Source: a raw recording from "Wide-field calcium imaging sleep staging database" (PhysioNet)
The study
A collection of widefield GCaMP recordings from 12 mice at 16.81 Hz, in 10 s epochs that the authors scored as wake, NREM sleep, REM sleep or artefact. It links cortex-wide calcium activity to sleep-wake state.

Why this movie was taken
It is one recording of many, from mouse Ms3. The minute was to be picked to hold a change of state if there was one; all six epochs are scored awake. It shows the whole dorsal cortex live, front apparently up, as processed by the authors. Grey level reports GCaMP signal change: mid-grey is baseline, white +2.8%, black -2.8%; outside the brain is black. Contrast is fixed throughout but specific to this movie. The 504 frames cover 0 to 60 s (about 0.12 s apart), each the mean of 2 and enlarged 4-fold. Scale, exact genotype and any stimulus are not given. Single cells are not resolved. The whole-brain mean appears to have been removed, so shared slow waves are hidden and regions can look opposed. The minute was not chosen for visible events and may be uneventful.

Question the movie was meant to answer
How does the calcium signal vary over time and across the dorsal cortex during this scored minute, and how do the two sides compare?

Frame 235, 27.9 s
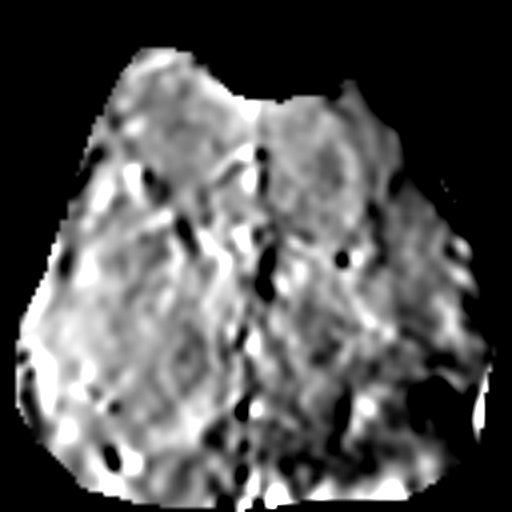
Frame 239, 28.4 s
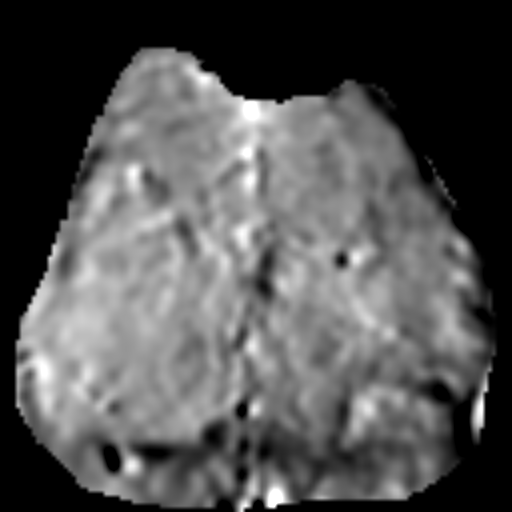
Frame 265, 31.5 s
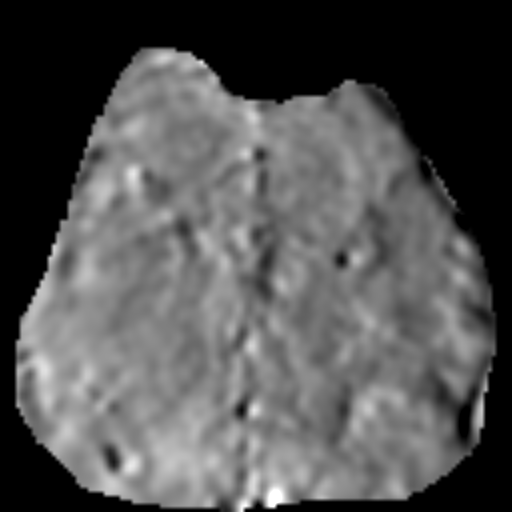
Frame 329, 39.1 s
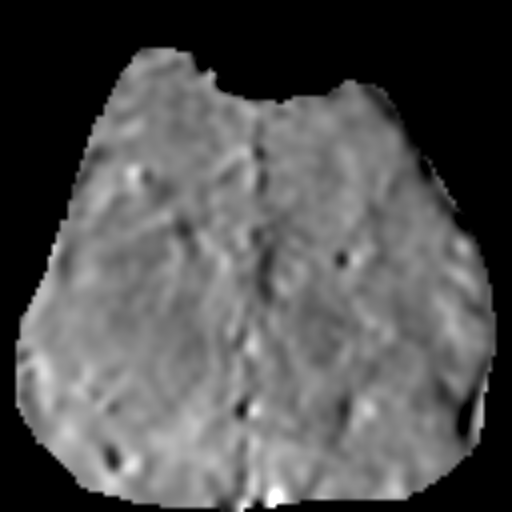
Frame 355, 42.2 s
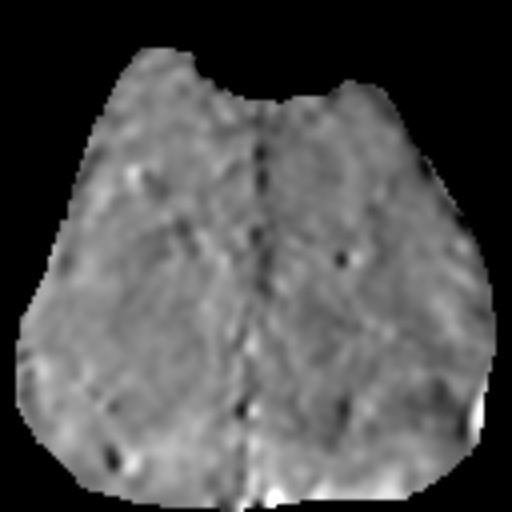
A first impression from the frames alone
A second stable position of the brain or head, held about 14 s, then left in about one step with overshoot. Frames show strong paired edges along presumed vessels at 27.9 s. They relax to about half strength, then stay nearly constant from about 28.9 to 41.7 s. They almost vanish by 42.5 s and return weakly with reversed order. A brain displaced by a transient movement would be expected to spring back gradually. A plateau ended by a sudden slip looks like two resting positions, or a posture held and released. The cause is inference; the step and plateau are visible.

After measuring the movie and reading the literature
Mouse brain image shifts sideways and stays shifted
In one recording of one mouse, the brain image appears to move slightly to one side, stay there for about 14 seconds and jump away again, leaving false 'brain signals' along vessels and edges that are not neural activity.

What moved cannot be tested here: there are no raw frames, fixed landmarks, EMG or video. What is seen is one held offset, in 1 of 6 movies, in one mouse.

A mouse held by the head still pushes and twists. Here such a movement, inferred and not recorded, seems to have left the imaged head slightly to one side for 14 s.

The first reader's description holds. Fine paired edges jump at 27.9 s to at least 2.3 times their later strength, pause at 1.25 for about 0.7 s, settle at 1.0 by 29.2 s, stay flat until 42.0 s and vanish in about half a second. The plateau slope matches earlier slow drift, so nothing springs back after the first second. Entry and exit, measured on separate frames, match in all 8 regions tested (r 0.92-0.97), while four quiet windows do not (-0.04 to 0.14).

Two points need correcting. About half of the 'overshoot' stays to the end, so it is a new level. And there are three long levels, not two. The position seems to be reset by each movement rather than switched between two fixed places.

The pattern fits a mainly sideways shift. Its power favours a left-right axis in both hemispheres, nearly vanishing across it, and integrating along that axis gives dark features of the same sign on both sides, which scrambled patterns did not (0 of 500). Calcium, dilation or defocus alone would not do this.

Some measurements go against a purely uniform shift. The nulls differ by 25-45 degrees between hemispheres, and the left rim barely changes while the right rim darkens strongly. Rotation, tilt or deformation probably adds to it. The opposed broad brightness of the two sides may be partly made by the authors' mean removal. The edges themselves cannot come from averaging, enlargement or excerpting; baseline division is what turns a shift into edges.

A smaller step on the same axis occurs in 1 of 3 other recordings of this mouse (Ms3_fc10, 53.3 s, r = -0.75); the held plateau recurs in 0 of 5 movies.

A whole-head, tilt or mount shift is favoured modestly over the brain sliding under the skull.

The record does not mention motion, and the source paper was not found. The nearest paper opened, PMC5327464, reports lateral motion at locomotion onset in head-fixed mice; PMC10375832 reports fast brain displacement relative to skull. Only the hold is left as new, and it is most likely an artefact.

The use is a warning: time scored awake contains 14 s of displacement signal that a filter for sudden movement would miss.

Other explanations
1. Brain moved relative to a still skull and stayed: about 30%. For: such motion is published; the axis differs by 25-45 deg between hemispheres, which could be deformation. Against: same sign and level on both sides, strong right-rim change. Not separable here.
2. Camera, lens or mount slip: about 15% (inside the 60% above). For: near-uniform field. Against: movement-like flashes come first, and it shifts again by itself.
3. Exactly two stable positions: about 10%. Against: three long levels plus one brief and slow drift along a second component.
4. Focus or tilt as a contributor: about 20%. For: left/right rim asymmetry and axis differences. Against as sole cause: defocus would not favour one axis with near-nulls.
5. Vessel dilation or haemodynamics: <3%. Against: paired opposite-sign edges on one axis, sub-second steps.
6. Neural activity: <1%.
7. Splice, repeated frames or codec: <3%. Against: graded entry and exit, distinct frames.

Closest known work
Nearest: PMC5327464, opened in part. Head-fixed mice, two-photon hippocampus; lateral motion is mainly medio-rostral and tied to locomotion onset, median 1.8 um in runs, and immobility of the animal does not mean immobility of the brain. Same: sideways displacement linked to movement. Differs: no held offset in the passages read.
PMC10375832, opened in part: head-restrained mice, medio-lateral and rostro-caudal brain displacement relative to skull, attributed partly to torsional forces from the body. Same: fast lateral shift. Differs: two-photon, small field, no 14 s plateau in the passages read.
PMC10570354, opened in part: widefield voltage imaging; motion and haemodynamic artefacts removed by reference-channel regression. Same: motion contaminates widefield signals. Differs: no held displacement in the passages read.
PMC7318612, not opened: z-motion correction.
Left as new: only the 14 s hold at an offset, seen once, cause untested.

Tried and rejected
Two-level model: rejected. Overshoot as the whole explanation of the reversed pattern: rejected, since about half persists to the end. Mirror-symmetric swelling: disfavoured, because integrated maps have the same sign on both sides. Purely uniform translation: not fully supported, nulls differ by 25-45 deg between sides. Shift axes at 51 and 96 deg: streaks. Step at 0.9 s as the same kind: only partly (r = 0.58, axis strength 0.06). Steps in Ms3_fc10 at 35 s and Ms3_fc9 at 32 s: different pattern; Ms5_fc11 at 42 s and Ms11 at 14.5 s: not testable with the template. Processing as the origin: averaging two frames, 4-fold enlargement and excerpting cannot make a held set of paired edges; division by a baseline turns a shift into edges and makes their sign relative to that baseline; mean removal can create left/right opposition. Absolute displacement was not estimated (no raw fluorescence).

